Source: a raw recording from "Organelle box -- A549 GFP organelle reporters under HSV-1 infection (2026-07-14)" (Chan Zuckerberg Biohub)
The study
Live A549 human lung adenocarcinoma cells, each well carrying one GFP-tagged organelle marker, are left uninfected or given mCherry-tagged herpes simplex virus 1 (HSV-1) at MOI 3 and imaged on a spinning-disk confocal every 3 h. This marker was filmed in 32 infected fields (wells C3, D3) and 18 uninfected fields (A3, B3).

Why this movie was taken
It is one infected field of a collection pairing organelle reporters with label-free, virus and DNA images; it was not chosen for what it shows. Top left: GFP labelled ATG101 (autophagosome formation sites), but the name is doubtful: the pattern matches EDC4 (P-bodies) on other plates, so lines may have been swapped. Top right: label-free phase, one plane. Bottom left: viral mCherry, which fills infected cells, one plane. Bottom right: Hoechst (DNA), one plane. Seven frames, 0 to 18 h after virus addition; 0.351 µm per pixel. GFP is a maximum projection that may not span the whole cell depth. Fluorescence is shown at gamma 0.7 with fixed contrast; bright parts can saturate. No bleaching, drift or focus correction. Cells may move, divide or detach unseen between frames.

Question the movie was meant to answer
Do the GFP pattern, cell shape, nuclei and viral signal change over 18 h after virus addition, and if so when and in which cells?

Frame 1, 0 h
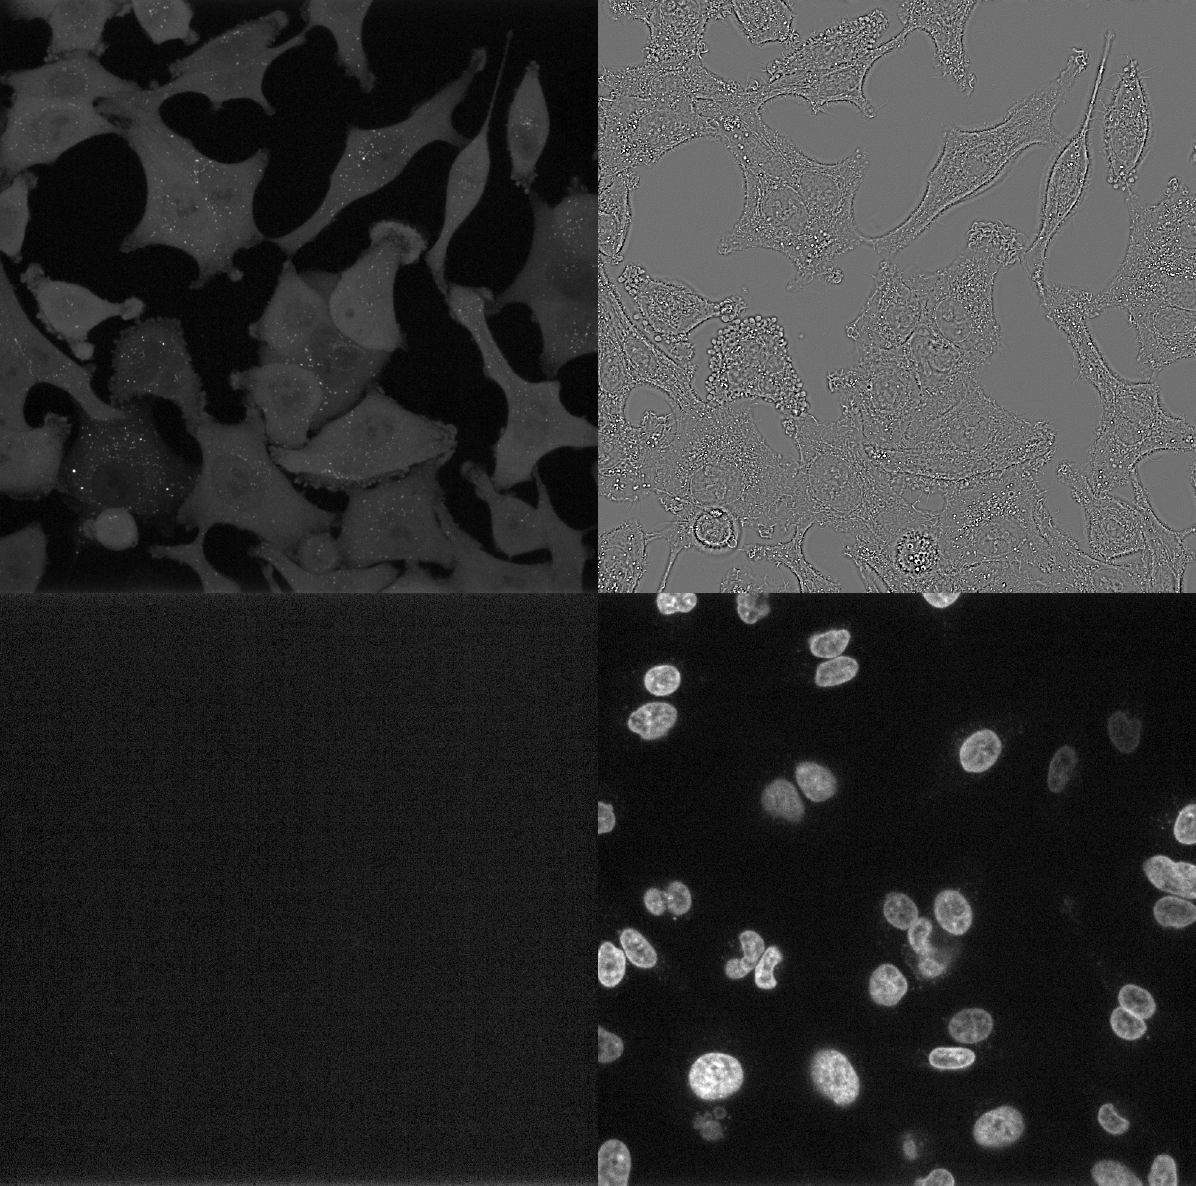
These A549 lung epithelial cells are about to face HSV-1, whose capsids travel to the nucleus and release DNA that is transcribed in immediate-early, early and late waves. In other work, replication compartments displace host chromatin, the viral nuclease vhs degrades mRNA, and ICP34.5 restrains autophagy through Beclin 1. The GFP marker could therefore report two different responses. ATG101 belongs to the ULK1 complex that starts autophagosomes, whereas EDC4 scaffolds mRNA decapping in P-bodies; the puncta alone cannot settle which protein this is. At MOI 3, nominally about 95% of cells should receive at least one infectious particle.

At 0 h the cells show no sign of infection. mCherry is at background everywhere, as expected before viral genes are expressed, though this says nothing about whether virions have bound. Most cells are spread and adherent, with protrusions and open space between them. GFP is mostly diffuse, with small scattered cytoplasmic puncta that vary in number between cells; one large, dim cell carries a few brighter ones. Most nuclei are smooth ovals with textured chromatin, and a few are lobed or indented. Two rounded cells overlie small, fragmented DNA. They could be damaged or multinucleated, or their nuclei may lie partly out of the plane; either way this is a baseline to separate from later viral damage.

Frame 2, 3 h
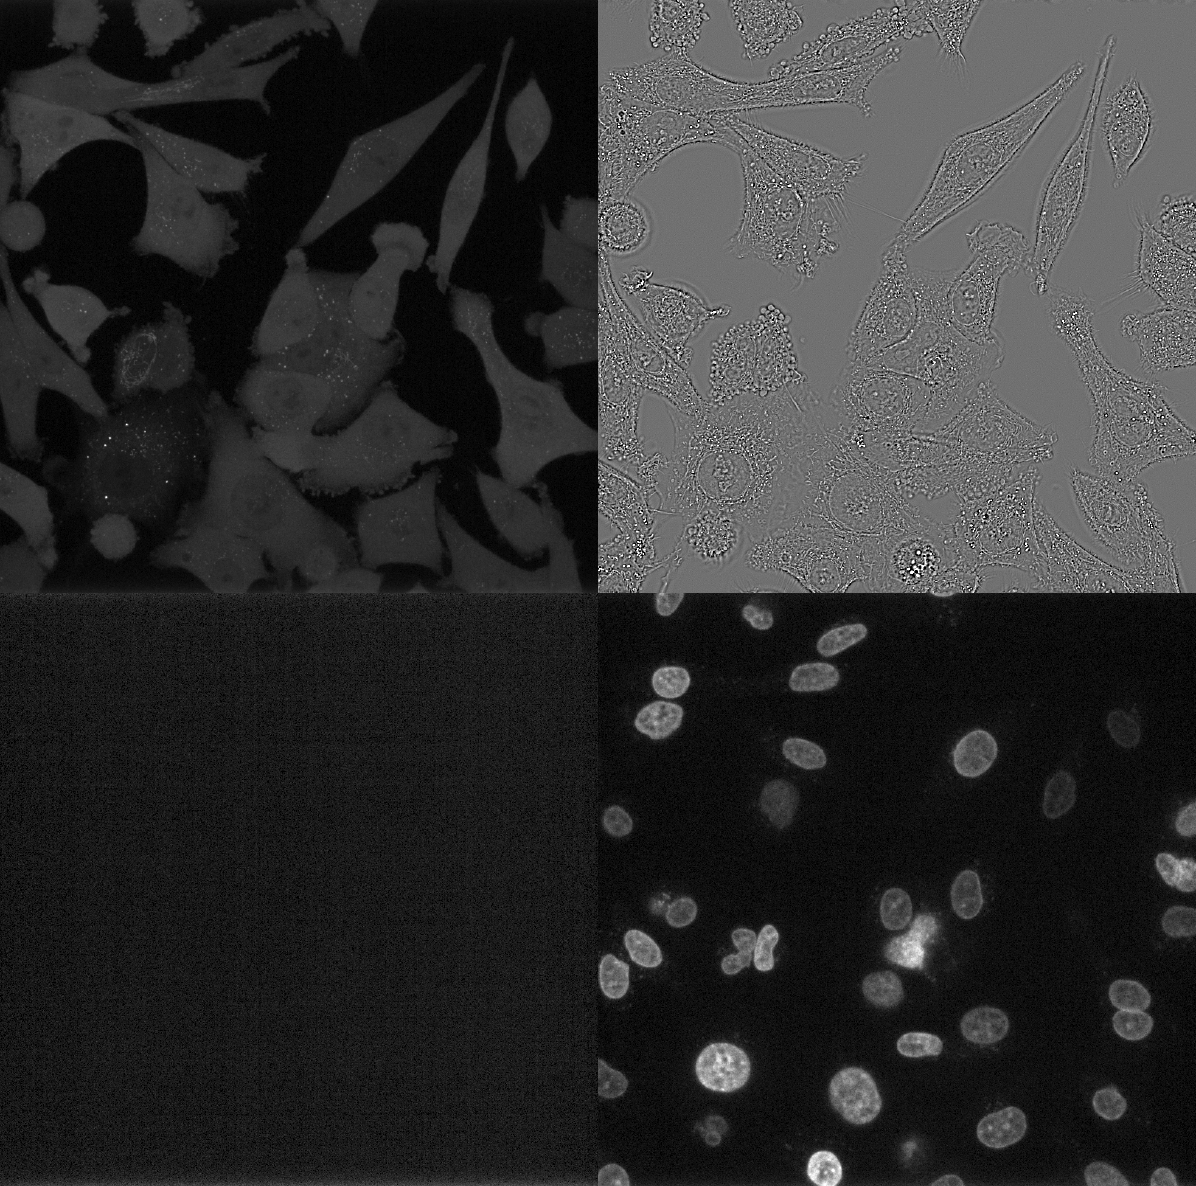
The virus has not yet produced detectable mCherry in any cell at 3 h, so infection, if under way, is still at entry or early gene expression. The marker is already changing: many spread cells have lost most of their small GFP puncta, the large diagonal cell falling from about 43 to 8 and the long spindle from about 15 to 4, while the large dim cell and a central cell keep most of theirs, which argues against focus loss alone. The virus need not be the cause: puncta also fall over these three hours in two of three uninfected fields, so recovery from handling is a sufficient explanation, although an early viral effect such as vhs delivered in the tegument could add to it. In one granular cell, GFP now lines thread-like arcs around its lobed nuclei, and a stretched upper cell carries similar streaks, a pattern neither marker identity predicts. No such network was seen in the uninfected fields.

Cells are also moving and reshaping. A cell at the left edge is now round but has an intact, uncondensed nucleus, so it is not in mitosis. Most nuclei keep their smooth outlines without clear chromatin margination. The central cell's DNA mass is brighter and irregular, but that cell remains well spread, so there is little sign that it is dying.

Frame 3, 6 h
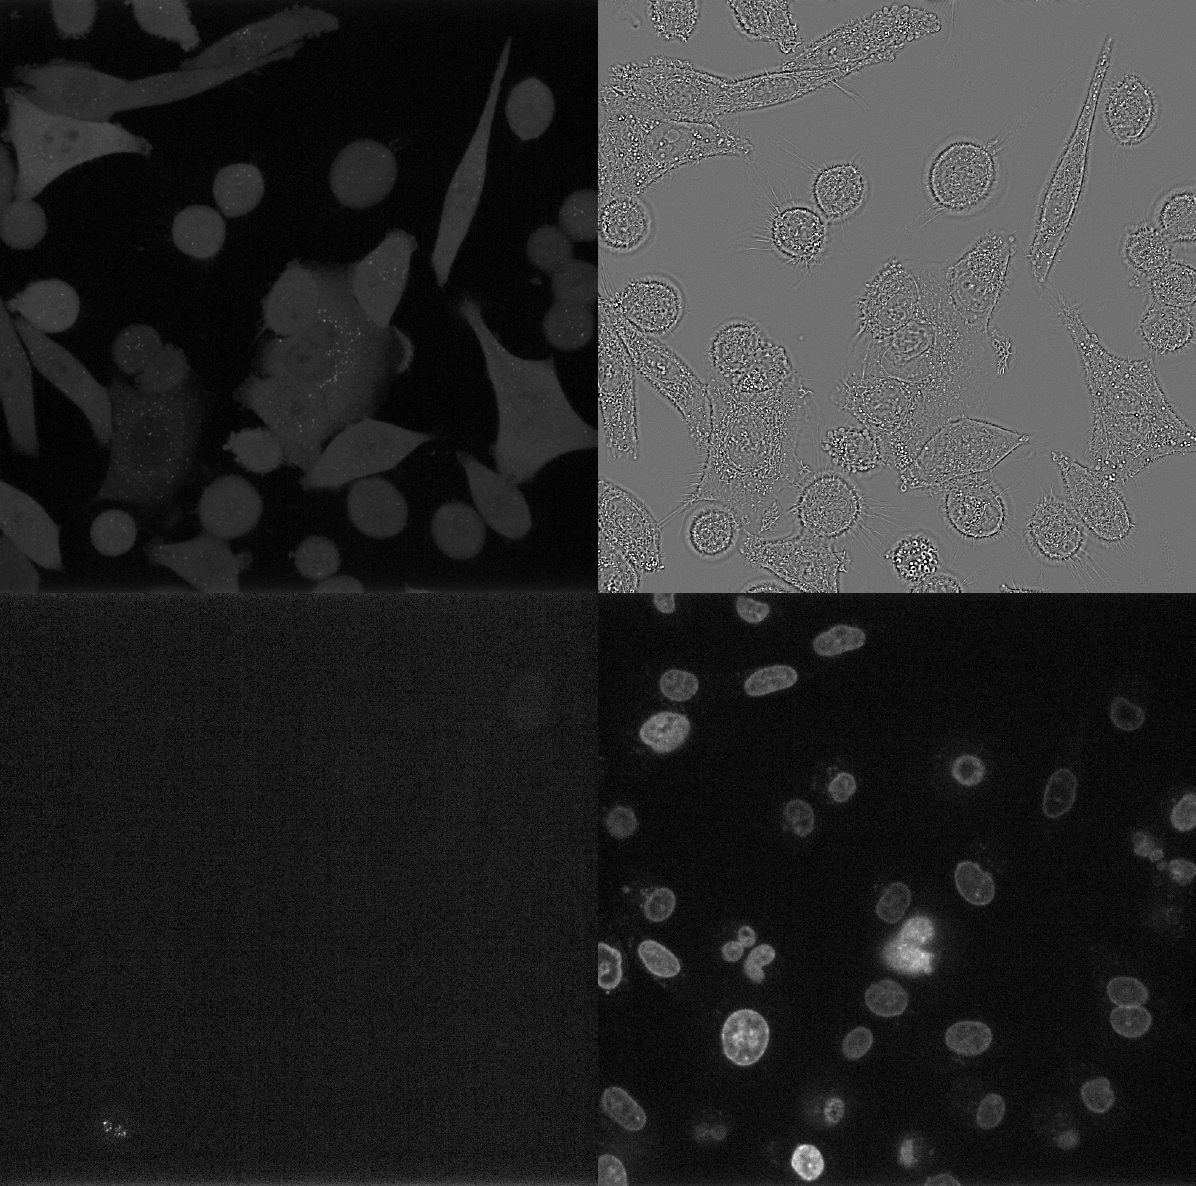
Many infected cells are now letting go of the substrate, the first cytopathic effect of HSV-1 in this field. Cells that were spread at 3 h, including the large diagonal one, are round and trail thin retraction fibres, and the share of the field covered by cells drops from about 53% to 39%. Uninfected fields at the same time spread further, so the virus inoculum, rather than handling alone, probably drives the loss of adhesion; in other work, cell rounding is the classical HSV-1 cytopathic effect (PMC10317221). The rounded cells' nuclei are smaller and lack mitotic chromosomes, so this is not division. The diagonal cell's chromatin now forms a ring around a dark centre, and a left-edge nucleus shows a similar rim. This fits replication compartments pushing chromatin outward, although a single plane cannot prove it.

mCherry is only just emerging, as a faint diffuse haze in the formerly spindle-shaped upper-right cell, now rounded. Rounding therefore precedes detectable reporter in most cells. Bright specks also appear, with a slight haze, in the lower-left round cell with fragmented DNA. They were absent at 3 h, so they may be an early viral signal, though autofluorescence is not excluded.

GFP puncta persist in the large dim cell, though its brightest have faded, and in the central cell. The thread-like arcs are gone as their cell rounds.

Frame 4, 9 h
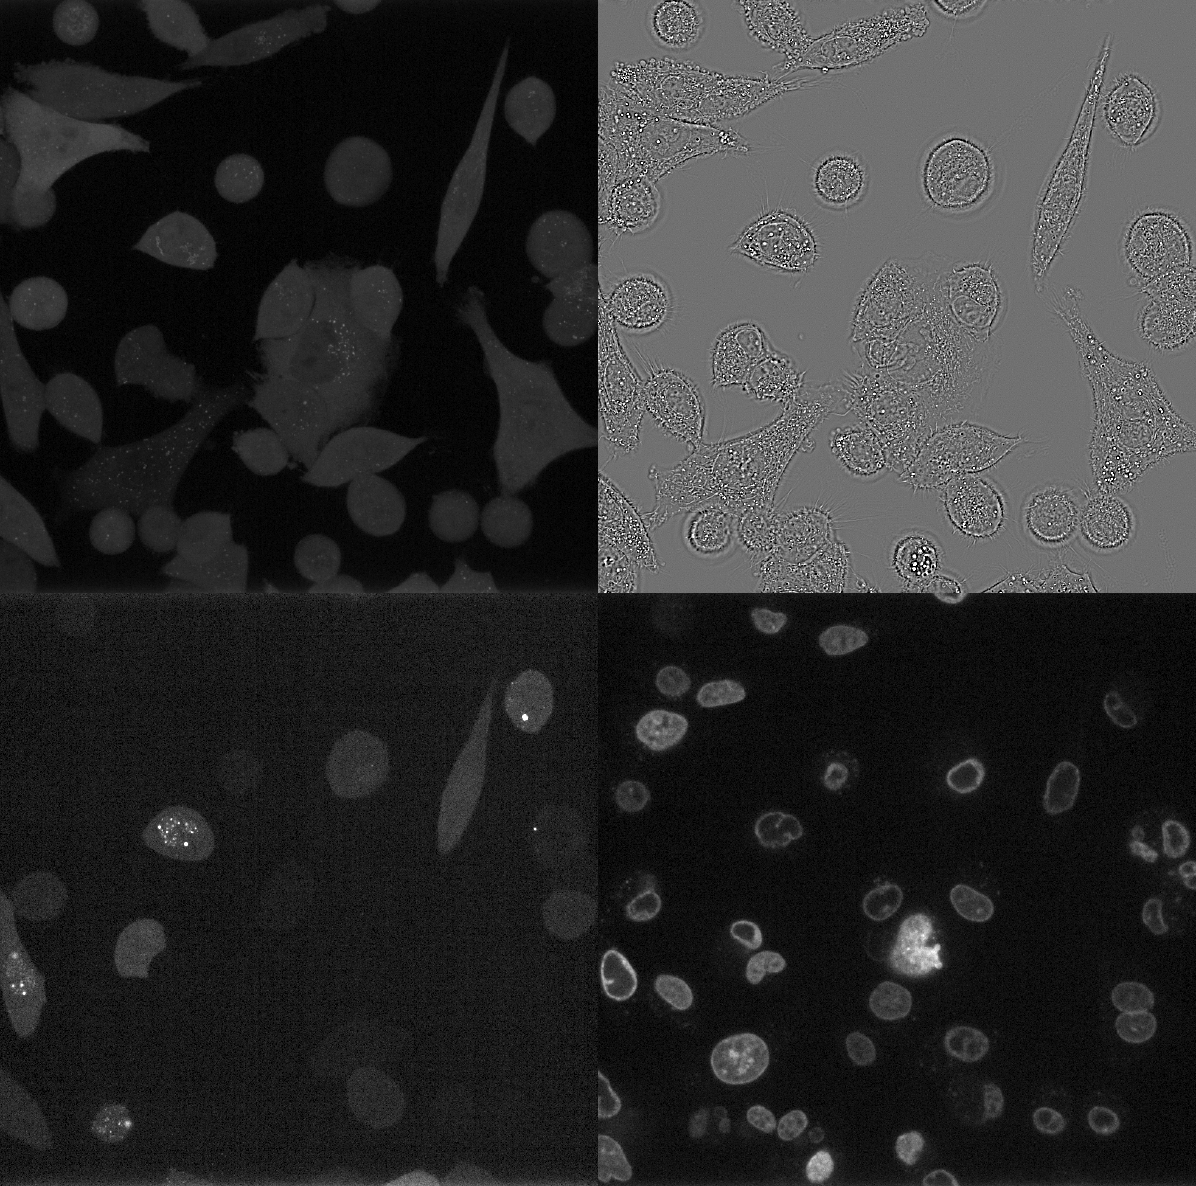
HSV-1 is now openly expressing its genes, about 9 h after addition. mCherry fills many cells at varying levels, and their chromatin is thinning to a rim around a dark interior: the oval upper-right cell, the large round cell, the left-edge cell, and the still-extended spindle. About half of the compact, measurable nuclei are now hollow, against almost none in uninfected fields. Such rims fit expanding viral replication compartments; in other work, these grew about tenfold between 6 and 11.5 h and displaced histones to the nuclear edge (PMC6832731). The spindle shows that this remodelling does not require rounding. One cell that was round at 6 h is now lemon-shaped, so rounding was not a one-way step in every cell.

Several mCherry-positive cells also carry bright foci overlying their nuclei, possibly nuclear accumulations of viral protein, although vesicles above the nucleus could look the same. The lemon-shaped cell has short GFP threads beside its nucleus, of unknown identity; they do not coincide with its mCherry foci.

The large dim cell stays spread, extends a new protrusion, and keeps textured chromatin, GFP puncta and background mCherry, so it is probably uninfected or lagging. The central cell also keeps its puncta. Round mCherry-positive cells, including those at the right edge, carry puncta too, at a density no lower than in negative cells, so puncta do not mark the cells that have escaped infection.

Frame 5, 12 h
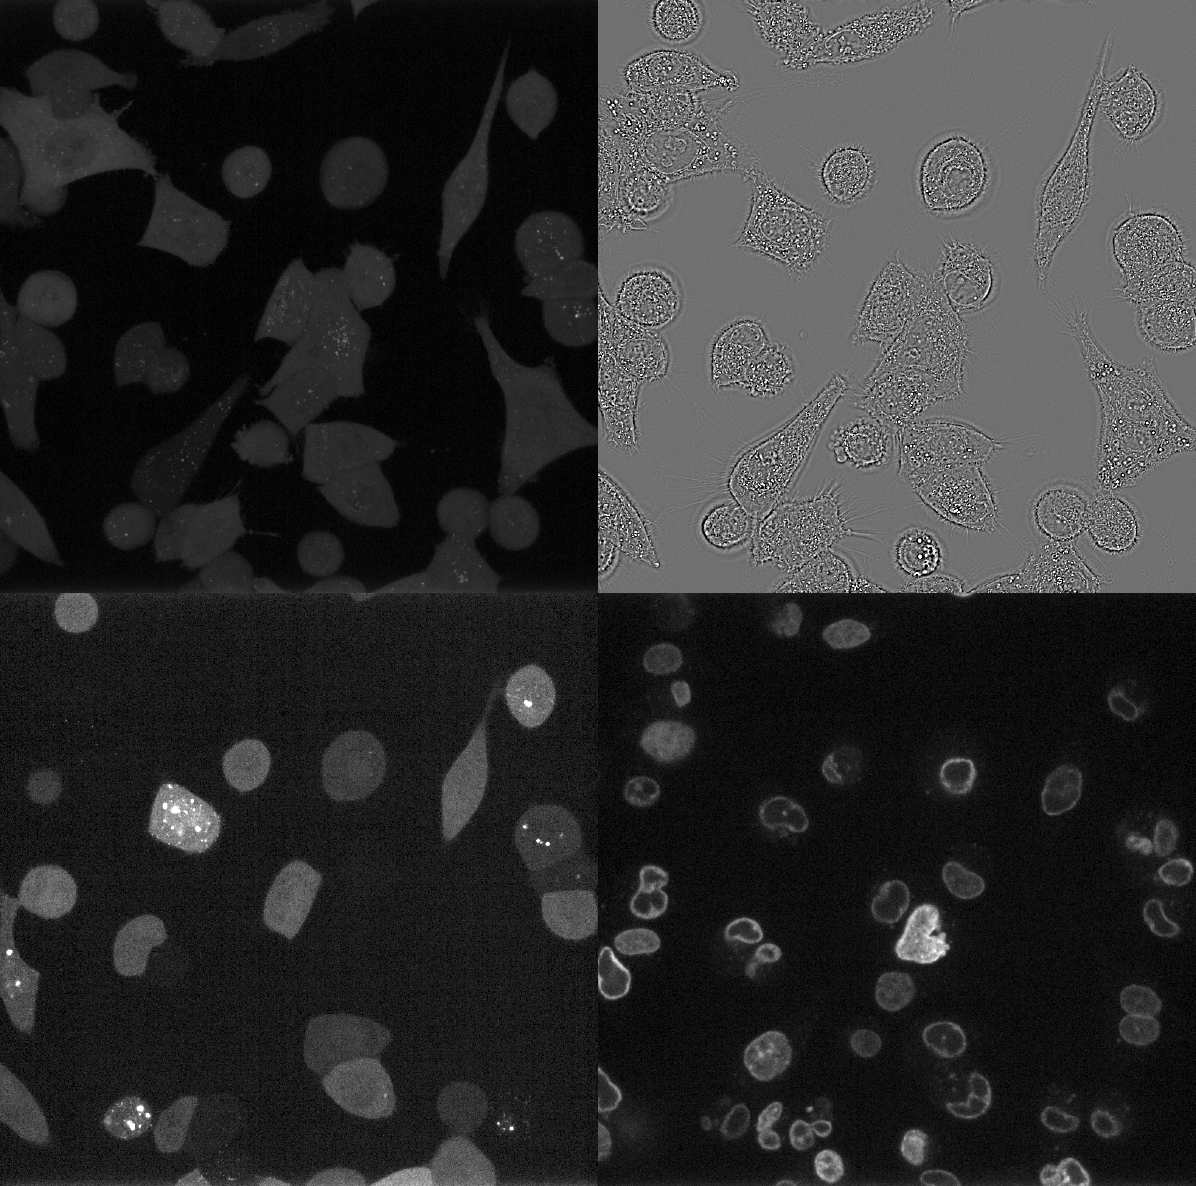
HSV-1 gene expression is spreading through the population and strengthening between 9 and 12 h. Earlier positives such as the spindle brighten, and several dim or silent cells now fill with mCherry, including the one beside the central cell. This probably reflects staggered primary infection, though early secondary spread is possible. More nuclei have hollow chromatin rims, some lobed, consistent with growing replication compartments.

Infection does not hold cells round: the mCherry-rich lemon-shaped cell is now angular and spread, and a lower round cell has flattened against its neighbour. The first cell has lost most of its GFP threads, and its mCherry foci are larger and extend beyond the nucleus, so nuclear accumulation cannot explain all of them.

The central and large dim cells have pulled in their margins while keeping puncta and near-background mCherry. The central cell's neighbour, whose mCherry has just risen, now carries curved GFP threads over its nuclear region, like those of the lemon-shaped cell at 9 h. The thread state is therefore not confined to one cell and can accompany the rise of viral expression. Right-edge positive cells still carry GFP puncta, some of them now larger.

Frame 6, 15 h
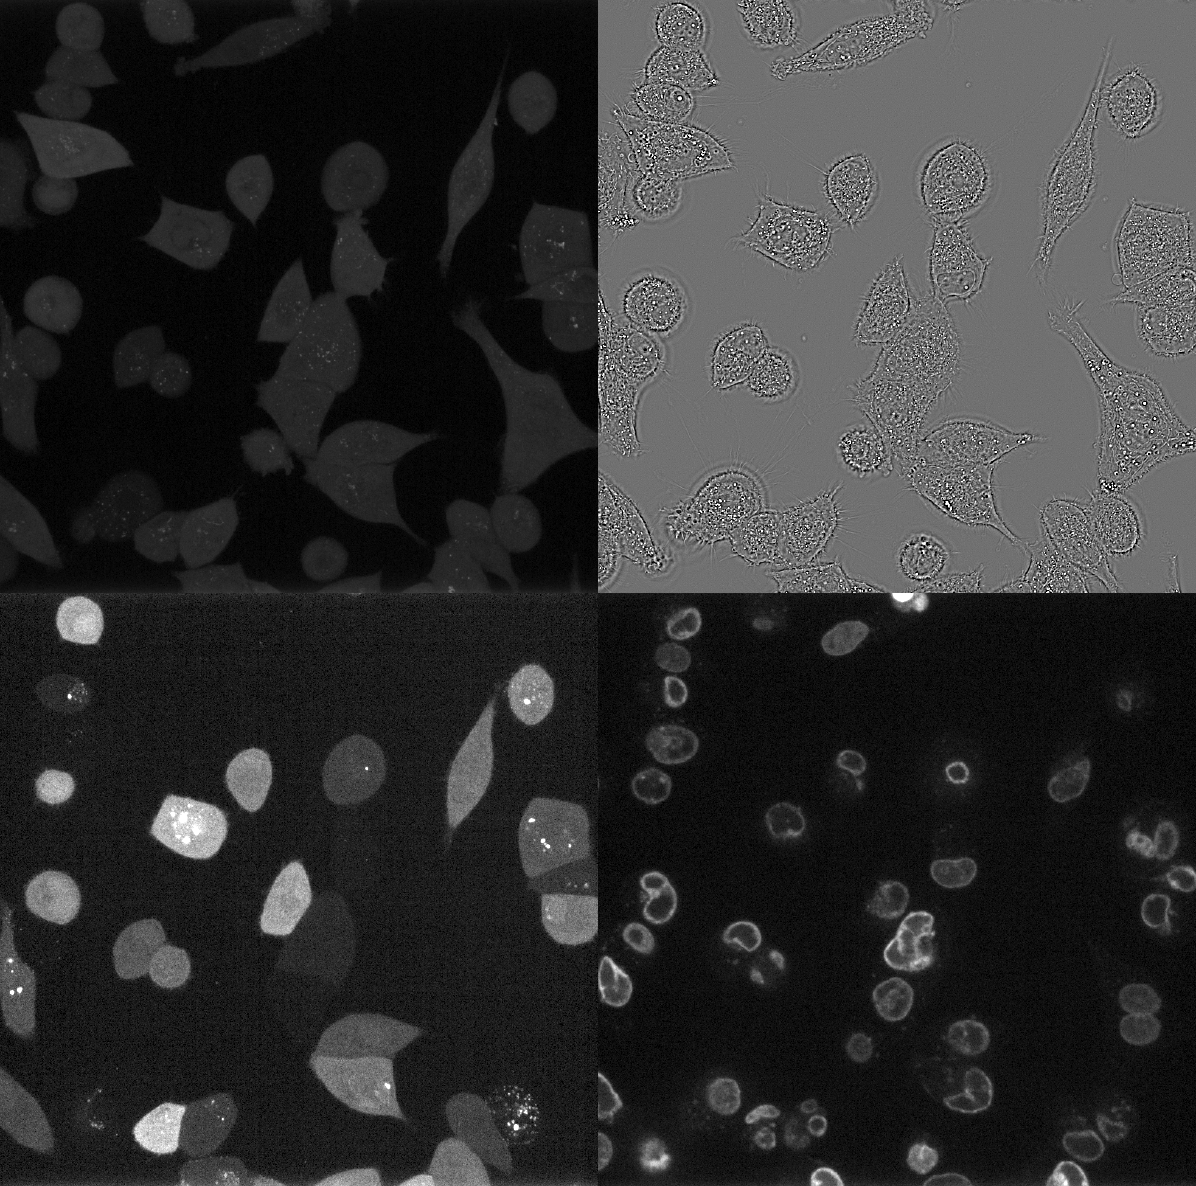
HSV-1 has probably now reached the central cell, the clearest holdout until now. Its bright, filled DNA mass has hollowed into lobed rims, as expected if replication compartments are pushing chromatin aside, while a faint mCherry haze is just appearing. Chromatin remodelling can therefore accompany barely detectable reporter, so low mCherry is not proof of an uninfected cell. Elsewhere viral expression strengthens: the small partner of the left-hand pair goes from near background to brighter than its companion, and the angular cell's mCherry foci cluster more heavily around its nucleus.

The large dim cell has rounded up, keeping GFP puncta, textured DNA and little mCherry beyond specks, so it could be early infected or stressed. Puncta also remain in the central cell and in the mCherry-positive right-edge cell, which has spread. The broad right-hand cell keeps two smooth nuclei and background mCherry yet shows few puncta, so puncta are a poor readout of infection here.

